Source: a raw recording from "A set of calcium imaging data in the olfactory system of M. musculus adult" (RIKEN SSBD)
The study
In vivo two-photon GCaMP imaging of the adult mouse olfactory system, from sensory neurons in the nose to their axon terminals in olfactory bulb glomeruli and to mitral/tufted (M/T) cells. The collection compares activity during nasal airflow and during odors at several dilutions.

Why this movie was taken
It is one of repeated trials (field anterior2, trial 1) in a series with airflow at rates 50, 100 and 200 (probably mL/min); here 100. It films M/T cell dendrites in glomeruli; the GCaMP variant is not recorded. Both panels show the same 509 x 509 µm field (1.99 µm per pixel). Left, gray: fluorescence, lightly smoothed. Right: dF/F against the mean of 0-9 s, 4 µm blur, detector offset not subtracted; black no change, red +30%, yellow +80%, white +150% or more, blue -25%, cyan -50%. There are 104 frames, 0.429 s apart (3-frame running mean), 0.0-44.2 s of a 45 s recording. Stimulus times are not recorded; onset at about 13 s is only inferred from sampled trials of the series, and the end is unknown. Motion and bleaching are uncorrected; sniffs are not resolved, and fast flicker or banding may be aliasing.

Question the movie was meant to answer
Does M/T dendrite fluorescence change during nasal airflow at this rate, and if so where, when and in which direction?

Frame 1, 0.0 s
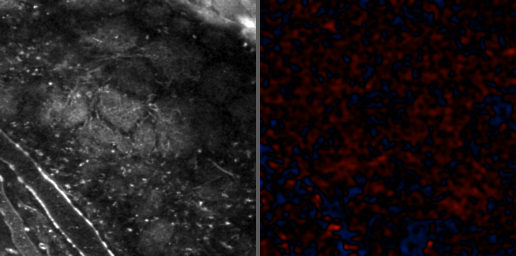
Mitral and tufted (M/T) cells are at rest here, before the inferred airflow onset. Each M/T cell normally sends a primary dendrite into one glomerulus, where its tuft receives glutamate from axons of sensory neurons sharing one odorant receptor, while periglomerular and short-axon cells supply inhibition. GCaMP reports calcium entering these tufts through synaptic receptors and voltage-gated channels, so excitation should brighten a glomerulus and suppression of ongoing firing can dim it.

The tufts form a cluster of rounded, finely textured glomeruli in mid-field, separated by dark seams probably occupied by unlabelled juxtaglomerular cells and glia; thin labelled processes, probably dendrites, run between and above them. Large vessels with bright walls and dark lumens cross one corner, and the scattered puncta could be small processes or autofluorescent granules.

In other work, many sensory neurons also respond to pressure, so airflow alone can drive glomeruli; this trial asks whether it excites or suppresses these M/T cells. No glomerulus yet stands out in dF/F: weak, patchy deviations ignore glomerular borders. Their slight positive bias could be early bleaching or slow drift in resting calcium, and the stronger specks near the vessels probably reflect movement.

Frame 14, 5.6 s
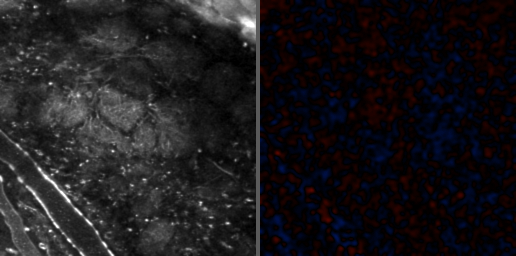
The M/T tufts remain near their resting calcium level, with weak spontaneous fluctuations and no sustained response, as expected before the inferred airflow onset. Some of these fluctuations now respect glomerular borders, unlike the patchy ones at the start: the central polygonal glomerulus dims slightly as a unit around 2.6 s, then is marginally above baseline by 5.6 s, while its dim upper neighbour and a glomerulus beside it brighten faintly near 3.9 s.

Tufts sharing one glomerulus receive common sensory and periglomerular input, so small shared swings are plausible. They could follow breathing, sampled too slowly here to resolve, although slight focus shifts could also contribute. Each is far below the +30% or -25% marks and brief, so none counts as a response.

The initial positive bias disappears within about 2 s, so slow drift explains it poorly; brief spontaneous activity or rapid early bleaching fits better. Specks along the vessel walls keep changing sign, supporting movement there.

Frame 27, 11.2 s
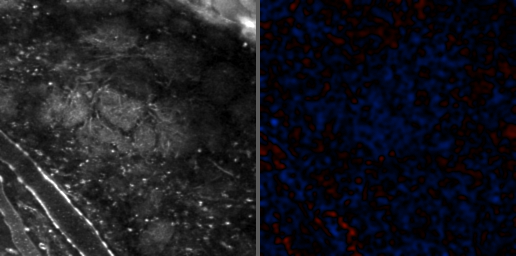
The M/T tufts are still in their spontaneous, pre-response state: calcium drifts weakly up and down and no glomerulus holds a change, consistent with airflow not yet having reached the nose. Much of the glomerular cluster dips slightly at 7.3 s. By 8.6 s the glomeruli flanking the central polygonal one are marginally above baseline while it stays near zero, and at 9.4 s the faint brightening has moved to the dim glomeruli above the cluster. It fades by 10.3 s, and a shallow dip covers the central cluster at 11.2 s.

Because neighbouring glomeruli rise at different moments, a uniform brightness change explains this poorly. Separate receptor inputs with different respiratory timing, sampled too slowly, could produce it, though local tissue movement remains possible. The 11.2 s dip resembles the one at 7.3 s, which reversed within about a second, so it is not yet evidence of suppression or bleaching; only persistence beyond the inferred onset would make it so.

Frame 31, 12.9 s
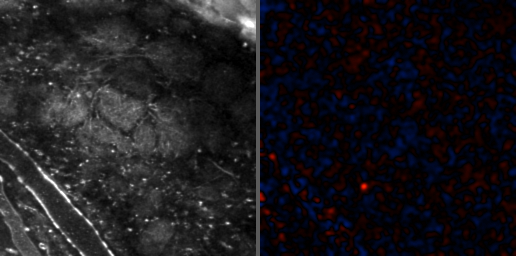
The M/T population is still in its spontaneous state just before the inferred airflow onset, and the dip across the central cluster now ends much as the one at 7.3 s did. It holds for about a second, retreats by 12.4 s to the central polygonal glomerulus and, more deeply, its small lower neighbour (about 6% below baseline), and by 12.9 s only a trace remains in that neighbour. This reversal argues against bleaching and against the start of lasting suppression. A pause in synaptic drive or a slow breath could lower tuft calcium like this, but slight tissue movement could too.

Dim tissue beside the cluster brightens faintly at 12.4 s and weakens again, so it is not a response.

The sharper changes are very local. A punctum and a neighbouring forked process above the leftmost bright glomerulus brighten at 12.0-12.4 s and then fade, while a lone punctum below the cluster climbs to about +30% or slightly more by 12.9 s. These could be calcium transients in single processes, or structures drifting into focus; neither amounts to recruitment of a whole glomerulus.

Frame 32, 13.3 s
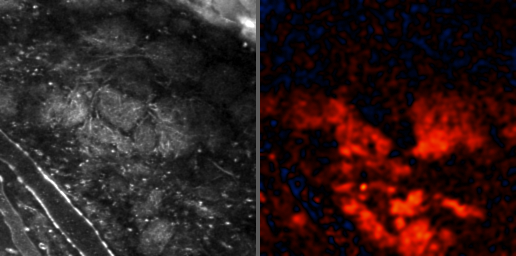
M/T dendrites in many glomeruli are now excited together: tuft calcium rises across several of them within about one frame, at the inferred airflow onset. The leftmost bright glomerulus, those below and beside the central polygonal one, and patches of tuft down to the lowest glomerulus average about +20% to +30%. The three-frame averaging understates the true size of this early rise.

The central polygonal glomerulus and its small lower neighbour stay near baseline, although active tufts touch their borders and the vessels have not moved. This selectivity argues against movement or a global brightness change. It fits airflow driving sensory neurons of some receptor types, whether by pressure or trace odor, with glutamate depolarizing their M/T tufts; inhibition may hold the silent pair down.

The dim upper glomeruli also look unchanged, but the roughly level boundary suggests their lines were scanned before onset. The bright punctum below the cluster persists, now among widespread activity.

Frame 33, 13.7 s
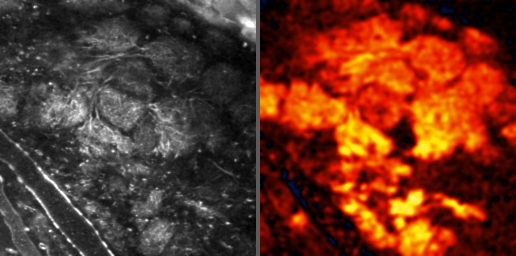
Excitation now spans nearly all the glomeruli in view, so this airflow recruits M/T tufts of many receptor types. The dim upper glomeruli rise together to about +25% to +50%, supporting the idea that their lines were scanned before onset at 13.3 s. The early responders more than double, most of them to about +55% to +70%; frame averaging exaggerates how gradual this looks.

The central polygonal glomerulus has joined at about +30%, so it was not silent, as I suggested earlier, but weaker and slightly later than neighbours scanned on the same lines. Only its small lower neighbour stays near baseline, a sharp gap between two strongly active glomeruli. Its receptor type may be insensitive to this stimulus, or inhibition may cancel its drive.

Thin processes above the cluster also brighten, probably dendrites carrying spike-driven calcium. The large vessel's lumen gains only about 5%, probably light spreading from active tissue, so a global brightness change cannot explain the response.

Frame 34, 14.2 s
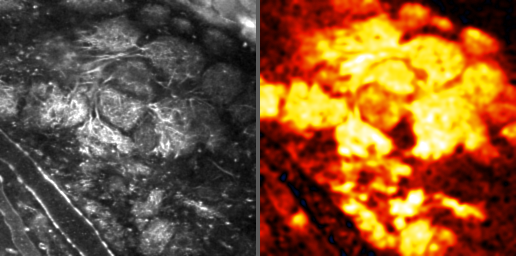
The M/T response keeps growing: tuft calcium has risen in nearly every glomerulus, most now at about +80% to +120%. The glomerulus below the central polygonal one reaches roughly +140% in places, as do the processes bundled above the cluster. Thin extensions from the top of that glomerulus brighten with its tuft; they are probably dendrites, consistent with excitation spreading beyond the tufts, perhaps through back-propagating spikes.

The upper glomeruli roughly double while the lowest gains less, reaching about +100%. An abrupt onset caught partway through a scan and then averaged could explain much of this, so it need not mean that different inputs recruit them at different speeds.

The central polygonal glomerulus also roughly doubles but only to about +60%, its margin more active than its core, so it is now weaker rather than slower; its input may be weak or unevenly distributed among tufts. Its small lower neighbour shows only about +13%, no more than tissue outside the glomeruli, so this could be light from active neighbours. That stable difference supports receptor-specific drive or local inhibition.

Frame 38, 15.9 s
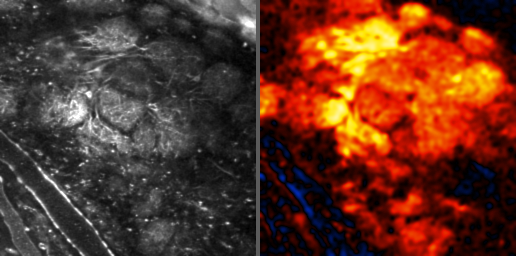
The M/T response peaks at 14.6 s, most glomeruli averaging about +95% to +140%, then falls quickly: by 15.9 s most glomeruli are at about +30% to +60%. The lowest glomerulus peaks slightly earlier, at 14.2 s. Such a fast fall means the excitatory drive has dropped well below its onset level. Sensory neuron adaptation, periglomerular inhibition or a brief stimulus could each explain it, and GCaMP's own decay probably smooths the drop.

The decay is uneven. The upper glomerulus with its bundled processes stays near +70% to +90%, and those below the central polygonal glomerulus and at the far side of the cluster near +60% to +65%. In the leftmost bright glomerulus only the side facing the centre stays high, still about +105%, perhaps because a few M/T cells keep firing there.

The small lower neighbour instead climbs to about +32% at 15.0-15.4 s, when the others and the light in surrounding tissue are already falling, so it was not unresponsive, as I suggested; its input is delayed or was initially inhibited.

The large vessel's lumen loses the faint glow it had at the peak, so that glow was probably spill-over light; dark lines now follow its walls, possibly the start of a blood-flow change or movement.

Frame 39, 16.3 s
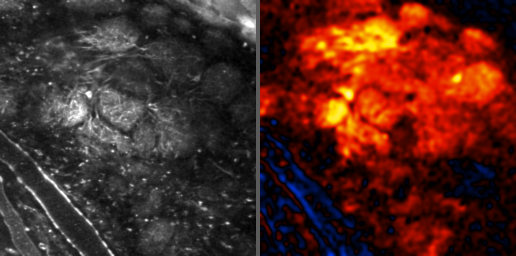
The M/T population keeps losing excitation, but unevenly: most tufts drop further while a few hold their calcium. The glomerulus below the central polygonal one falls from about +60% to roughly +40%, the far-side glomerulus falls to about +50% except for one persistent spot, and the lowest is near +15%. The upper glomerulus stays near +70%, the centre-facing side of the leftmost glomerulus near +85%, and the punctum beside it near +110%. Sustained firing in particular cells or slower calcium clearance could explain this.

The central polygonal glomerulus instead holds steady at about +38%, in strands resembling individual tuft branches. Calcium clearance alone would not do this, so some input probably continues there, perhaps paced by breathing. Its small lower neighbour drops from about +25% to +10%, so its late rise was only a brief transient.

Dimming now extends around the large vessel, suggesting a slight tissue or blood-flow change rather than neuronal suppression.

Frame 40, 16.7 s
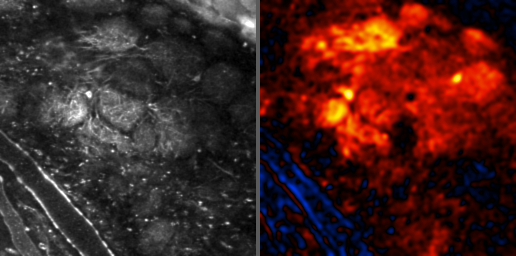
The M/T tufts keep losing calcium, and the response is narrowing to a few persistent sites. Most glomeruli are now at about +10% to +35%, the lowest nearest +10%. The central polygonal glomerulus falls with them from about +38% to +26%, so its earlier hold was brief and is only weak evidence for continuing input.

The upper glomerulus and the centre-facing side of the leftmost one fall by about a fifth, to roughly +60% and +70%, while many others lose nearly a third. The punctum beside the leftmost glomerulus and the spot at the far-side glomerulus barely change while their surroundings dim. That difference suggests firing or slow calcium clearance in individual processes, rather than shared glomerular drive.

The small lower neighbour is back at baseline. The large vessel has begun to widen, its two walls moving apart by about 1 µm, which suggests that the burst of activity is drawing in more blood. Extra blood absorbing light could explain the shallow dimming that spreads through tissue outside the glomeruli, so I would not call any of it suppression yet.

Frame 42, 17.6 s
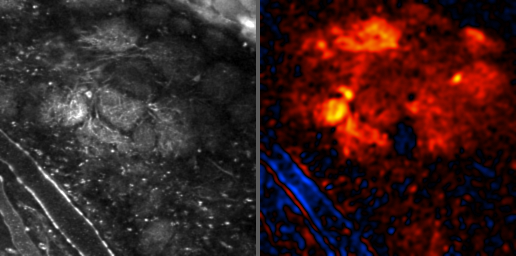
The M/T population continues to lose excitation, while one glomerulus goes the other way and drops below its resting calcium. The small lower neighbour of the central polygonal glomerulus, near zero at 16.7 s, dims as a unit by 17.2 s and is about 4% below baseline at 17.6 s. The dip stops at its border, with tufts on either side still about +20% to +30%, while the dimming in tissue beyond the cluster has become patchier. This makes suppression more likely than I allowed at 16.7 s: periglomerular or short-axon inhibition, or withdrawn input, could reduce ongoing M/T firing here. The change is small, no deeper than its brief spontaneous dips before airflow, so only persistence would set it apart; a local focus change is not excluded.

Elsewhere decay is uneven. The upper glomerulus falls to about +45%, and the central polygonal one to about +17%. The centre-facing side of the leftmost glomerulus stops declining, near +70%, so probably some M/T cells there still fire.

The large vessel keeps widening, to about 1.5 µm above its resting width, with dark and bright lines along its separating walls; this is dilation rather than displacement, and fits increased blood supply to the active tissue.

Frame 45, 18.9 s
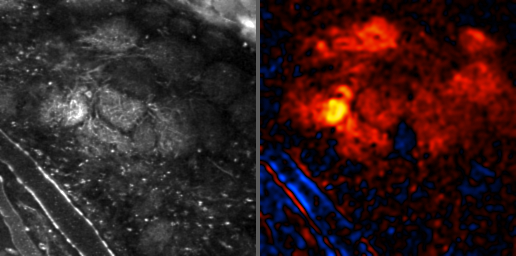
The M/T response is splitting into opposite trends: most tufts keep losing calcium, while the centre-facing part of the leftmost bright glomerulus gains it again, climbing from about +70% to roughly +80% to +85%. Clearance alone cannot produce a rise, so these tufts are probably receiving or generating renewed excitation. The rest of that glomerulus rises with it, but only from about +20% to +27%. The shared timing suggests common input, with a few M/T cells firing more than the others; the compact patch may instead be a separate small glomerulus with its own receptor type but similar timing.

The punctum beside it fades, as does the spot at the far-side glomerulus, so their persistence is ending. The upper glomerulus falls to about +35%. The central polygonal glomerulus stays near +20%.

Its small lower neighbour remains about 5% below baseline, with the same border, for well over a second. That persistence favours inhibition or withdrawn input. The paired lines along the large vessel mark its walls standing about 1.6 µm further apart, a sustained dilation; tissue shift within the plane is only about half a micrometre, too little to produce the dip, though a focus contribution remains possible.

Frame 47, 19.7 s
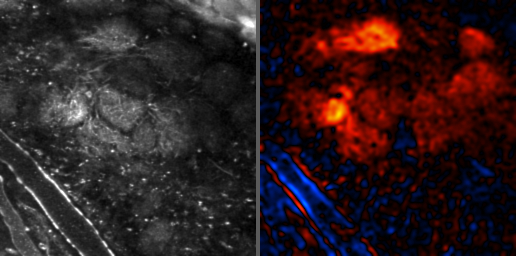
The renewed excitation is moving between glomeruli: the centre-facing part of the leftmost glomerulus now loses calcium, from about +80% to +55%, while the upper glomerulus reverses its decline and climbs from about +34% to +43%. The upper rise fills the body of that glomerulus, whereas the thin processes between it and the cluster fade, so shared input to its tufts is more likely than a change in one dendrite. Because the two sites move in opposite directions at once, neither slow clearance nor a global brightness change explains them. Each probably receives its own intermittent drive. Two of three repeat trials show the same alternation at nearly the same times, so it seems tied to the airflow or to breathing reset by it, rather than to free breathing.

Most other tufts keep decaying, the central polygonal glomerulus to about +14%. The far-side glomerulus and the brightest far upper one hold near +17% to +23%, so their input may be more sustained.

The small lower neighbour stays about 4% to 5% below baseline. The large vessel also stays dilated, so the extra blood supply outlasts the strongest activity.

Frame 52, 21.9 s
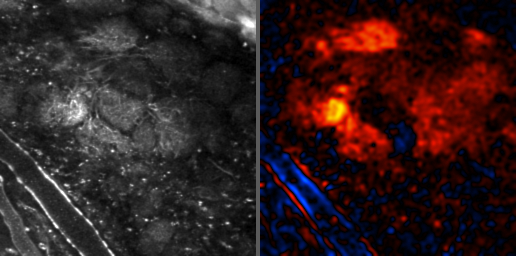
M/T activity is diverging further between neighbours: the central polygonal glomerulus loses most of its remaining calcium, from about +14% to +3% or +4% by 21.5 s, while tufts around it regain some. The centre-facing part of the leftmost glomerulus dips to about +50% at 20.2 s and climbs back to about +70%, the glomerulus below the polygon rises from about +16% to +22%, and the one beside it from about +12% to +19%. Renewed sensory drive to some receptor types probably sustains these rises. The polygon may simply have lost its input, or lateral inhibition from active neighbours may be helping to silence it.

The upper glomerulus peaks near +50% at 20.2 s, just when the leftmost site is lowest, then slips to about +35%, which supports separate drives. The far-side glomerulus and the brightest far upper one hardly change, at about +17% and +23%, so their input is steadier.

The small lower neighbour stays 5% to 6% below baseline across its whole outline. The dilated vessel hardly changes while these glomeruli rise and fall, so neither movement nor blood volume explains their swings.

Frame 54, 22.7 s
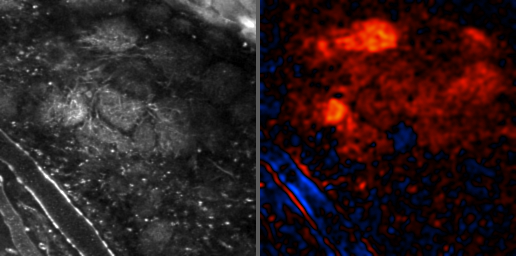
The M/T population's balance of excitation swings again: the tufts that had just regained calcium lose it, while quieter neighbours recover. The centre-facing part of the leftmost glomerulus falls from about +70% to +45%, and the glomeruli below and beside the central polygonal one drop from about +20% to +12%. The polygonal glomerulus rises from about +3% to +11%, mostly in the last frame, and the upper glomerulus edges up to about +39%. The far-side glomerulus barely changes.

This repeats the opposition seen at 19.7 s, suggesting two groups of inputs with different timing. The leftmost and upper sites oppose each other in all three repeat trials as well, so this is a property of their inputs rather than chance; distinct phases of breathing or of the airflow delivery, sampled too slowly to resolve, could produce it. Release from lateral inhibition could also help the polygon recover, but the movie cannot separate these.

The polygon's silence was therefore brief, not lasting loss of input. Its small lower neighbour does not share the recovery: it stays about 7% below baseline across its whole outline, supporting its own sustained suppression.

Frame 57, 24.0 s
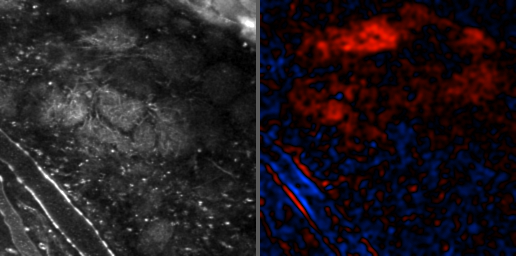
M/T excitation now falls across the whole population instead of swinging between groups, suggesting a loss of shared drive. The centre-facing part of the leftmost glomerulus declines first, from about +45% to +20%. The upper glomerulus rises slightly until 23.2 s, to about +43%, then drops to about +25%, mostly in the last two frames. The central polygonal glomerulus keeps its small recovery until 23.6 s, then returns almost to baseline, and the far-side glomerulus weakens from about +20% to +9%.

The airflow has probably stopped, about 10 s after its inferred onset: all three repeat trials lose their activity at this same moment, which a chance pause in breathing-paced input would not do. A shared inhibitory phase at a fixed delay is not excluded.

Tissue outside the glomeruli also dips by a percent or two at 24.0 s, so a small part of the drop may be optical or from blood volume, with the vessel still dilated. The small lower neighbour stays about 5% below baseline, but its border now blurs into this dimming, making this frame weaker evidence for its own suppression.

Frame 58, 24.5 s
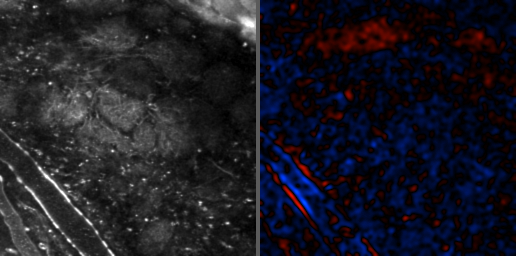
M/T excitation keeps collapsing across the population, which strengthens the case that the shared drive ended near 24 s, probably because the airflow stopped. The upper glomerulus loses more than half its remaining calcium in one frame, from about +25% to +10%. The centre-facing part of the leftmost glomerulus shrinks from about +20% to +4%, and the rest of the cluster reaches baseline or just below. Sites that had swung in opposition now fall together, as expected if no new input arrives and tufts simply clear calcium. The brightest far upper glomerulus keeps a weak signal, about +8%.

The shallow dip, about 3% to 5%, now covers most of the cluster and the tissue around it, ignoring glomerular borders. The large vessel is still dilated, so extra blood absorbing light may explain this better than inhibition; slight focus change or a post-stimulus drop in M/T firing could also contribute. The small lower neighbour, about 6% below baseline, hardly stands out from its surroundings, so its own suppression has either eased or become masked.

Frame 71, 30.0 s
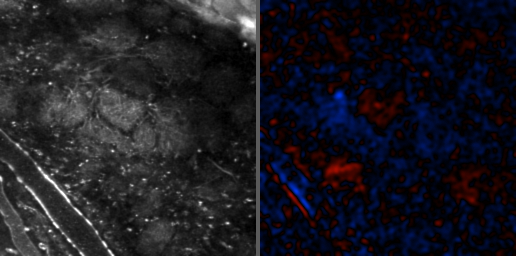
M/T excitation ends in most of the glomeruli that had responded, supporting an airflow stop near 24 s, and a different, weaker pattern follows. The upper glomerulus is near baseline by 24.9-25.3 s; one far upper glomerulus holds about +10% until about 28 s, then fades.

From about 26.6 s the central polygonal glomerulus brightens as a unit to about +7%, weakens at 28.3 s and recovers by 29.2 s. A dim patch between the cluster and the large vessel, probably a deeper glomerulus, climbs steadily from 27 s to about +12% on average and +20% in its brightest part; it had also responded at airflow onset. Another patch beyond the cluster, which had not, brightens to about +5%. Meanwhile the leftmost glomerulus, earlier the most persistent responder, falls below baseline from 28.3 s, by about 9% in its formerly most active part and 4% elsewhere.

These opposite, glomerulus-sized changes argue against simple bleaching or brightness drift. The rise of the probable deeper glomerulus and the dip of the leftmost one recur after the collapse in all three repeat trials, so they probably belong to the airflow's aftermath: an off response or release from inhibition in one, and inhibition or sensory adaptation in the other. The polygon's rise repeats less reliably and may be returning spontaneous input. The large vessel is back near its resting width by about 28 s.

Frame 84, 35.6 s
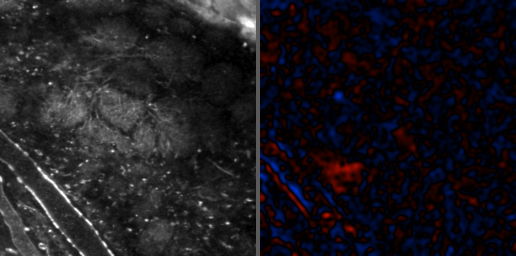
The M/T population is mostly settling back toward resting calcium, with weak, local activity replacing the airflow response. The central polygonal glomerulus peaks near +8% at 30.9 s, weakens unevenly and is at baseline by 35.6 s, while the patch beyond the cluster fades after about 32.6 s. The leftmost glomerulus recovers from its dip, so its depression was temporary, as expected of inhibition or sensory adaptation rather than bleaching. Only a compact spot at its edge stays dim, perhaps one process that has shifted out of focus.

The small lower neighbour, below baseline during much of the airflow response, rises to about +7% at 34.8 s and stays weakly raised, at about +4%. Coming about 10 s after the inferred stop, this looks more like returning spontaneous or breathing-paced input than immediate rebound from inhibition.

The probable deeper glomerulus near the vessel is no longer climbing: it levels off near +15%, sags to about +7% by 34.8 s and recovers to about +13%. Intermittent input could sustain it, but small remaining shifts of tissue leave a focus contribution possible.

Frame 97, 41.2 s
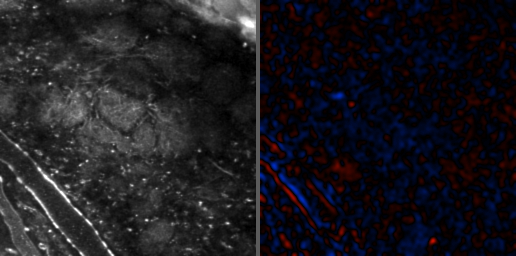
M/T tufts stay close to rest, and the last persistent signal now fades: the probable deeper glomerulus near the vessel holds at about +12% until 37.8 s, falls to about +4% by 39.0 s, is almost at baseline by 40.3 s, and recovers weakly to about +6% at 41.2 s. The tissue's position hardly changes through this fall, so a focus shift explains it less well than withdrawal of intermittent synaptic input.

Other tufts show only brief, glomerulus-sized fluctuations of a few percent. The central polygonal glomerulus rises faintly at 36.5 and 38.6 s, then the leftmost one, the dim upper neighbour and the patch beyond the cluster do so at 39.5 s. These resemble the swings before airflow, so spontaneous or breathing-paced input probably drives them again.

The small lower neighbour loses its slight rise by 36.5 s. A shallow dip over part of the cluster and the lowest glomerulus at 41.2 s is too weak to call suppression. The compact dim spot intermittently gains a bright partner beside it, supporting a displaced process.

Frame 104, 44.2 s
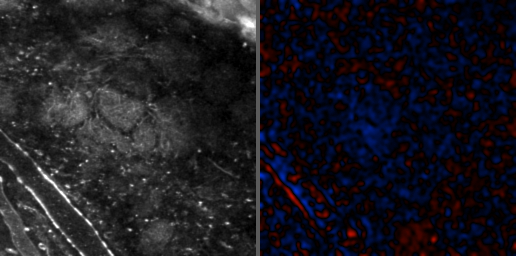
The M/T population ends the recording near its resting calcium, with only weak local fluctuations. The probable deeper glomerulus near the vessel loses its partial recovery by about 42.0 s, as intermittent input would. The centre-facing part of the leftmost glomerulus brightens faintly at 42.9 s, then fades, and tufts beside the central polygonal glomerulus rise by about 2% at 43.3 s.

The lowest glomerulus goes from about 5% below baseline at 43.3 s to about +5% at 44.2 s, while the central polygonal glomerulus, mostly its lower part, dips by about 5%. Separate spontaneous or breathing-paced inputs probably explain these opposing changes, but no later frames show whether they last, and the dip ignores glomerular borders, so it is weak evidence for inhibition.

Over the trial, the inferred airflow excited nearly every glomerulus within about 1.5 s. Excitation then narrowed to a few fluctuating sites before collapsing near 24 s; suppression was small and local, and the large vessel dilated for about 10 s. The return to rest argues against substantial bleaching, though one trial cannot separate pressure from trace odor.

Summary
Sensory neurons expressing one odorant receptor converge on a glomerulus and excite its M/T dendritic tufts, while local interneurons inhibit them; GCaMP reports the resulting calcium. From 0 to 12.9 s the tufts stayed near rest, with weak fluctuations. At 13.3 s, the inferred airflow onset, many glomeruli brightened together. By 13.7 s nearly all had joined, and most averaged about +95% to +140% at 14.6 s. The central polygonal glomerulus responded more weakly, and its small lower neighbour rose late, to about +32% at 15.0-15.4 s. Calcium had dropped to about +30% to +60% in most glomeruli by 15.9 s, probably through sensory adaptation, inhibition or reduced stimulation. Activity then narrowed to a few sites, mainly the upper glomerulus and part of the leftmost one, which rose and fell in opposition (18.9-22.7 s). The small neighbour dipped about 5% below baseline from about 17 s, and the large vessel widened by about 1.6 µm from about 16.5 s, returning by about 28 s. Near 24 s the remaining excitation collapsed, probably because airflow stopped. Weak local changes followed, and most tufts were near rest at 44.2 s.

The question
Yes, M/T dendrite fluorescence changes, and mainly upward. Nearly every visible glomerulus brightens from 13.3 s, most peaking at 14.6 s. A weaker, uneven response lasts until about 24 s (compare 0.0, 13.7, 17.6 and 24.0 s). Decreases are small and local, clearest in the small lower neighbour from 17.6 s. Glomerular borders and the near-rest state at 44.2 s argue against movement or bleaching as the main cause. The movie answers where, when and direction clearly. Attribution to airflow is still inferred, because stimulus times are not recorded, but three repeat trials start and collapse at nearly the same times, as expected of a timed stimulus. In other work, airflow alone drives about half of glomeruli, to differing degrees (reviewed in PMC13116878); this trial separates neither pressure from trace odor nor airflow from a change in breathing.

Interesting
The small lower neighbour stays near baseline between strongly active glomeruli, rises late as they fall, then dips about 5% for some 7 s. The same sequence recurs in three repeat trials, and tissue shift within the plane is too small to cause it. In a trial at rate 50 it dips even though its neighbours have returned near baseline, so ongoing activity next door may not be needed; lost input or lasting inhibition would fit. I am confident of the pattern, moderately of suppression; local GABA-receptor block would test it.

The centre-facing part of the leftmost glomerulus stays active and climbs to about +85% at 18.4-18.9 s while the rest stays near +27%, rising and falling with it. This could be a few M/T cells firing more, or a separate small glomerulus. It alternates with the upper glomerulus in every repeat trial, at matching times in two of the three, so the rhythm seems tied to the airflow or to breathing reset by it. I am confident of the pattern, not its cause; sparse labelling and a breathing record could decide.

After the collapse, a probable deeper glomerulus brightens from about 27 s while the leftmost one dips about 9%. Both recur in the three repeat trials, so an off response and a post-stimulus depression are likely, though small; varying airflow duration would test whether they follow offset. The central polygonal glomerulus's rise is less repeatable and may be spontaneous.

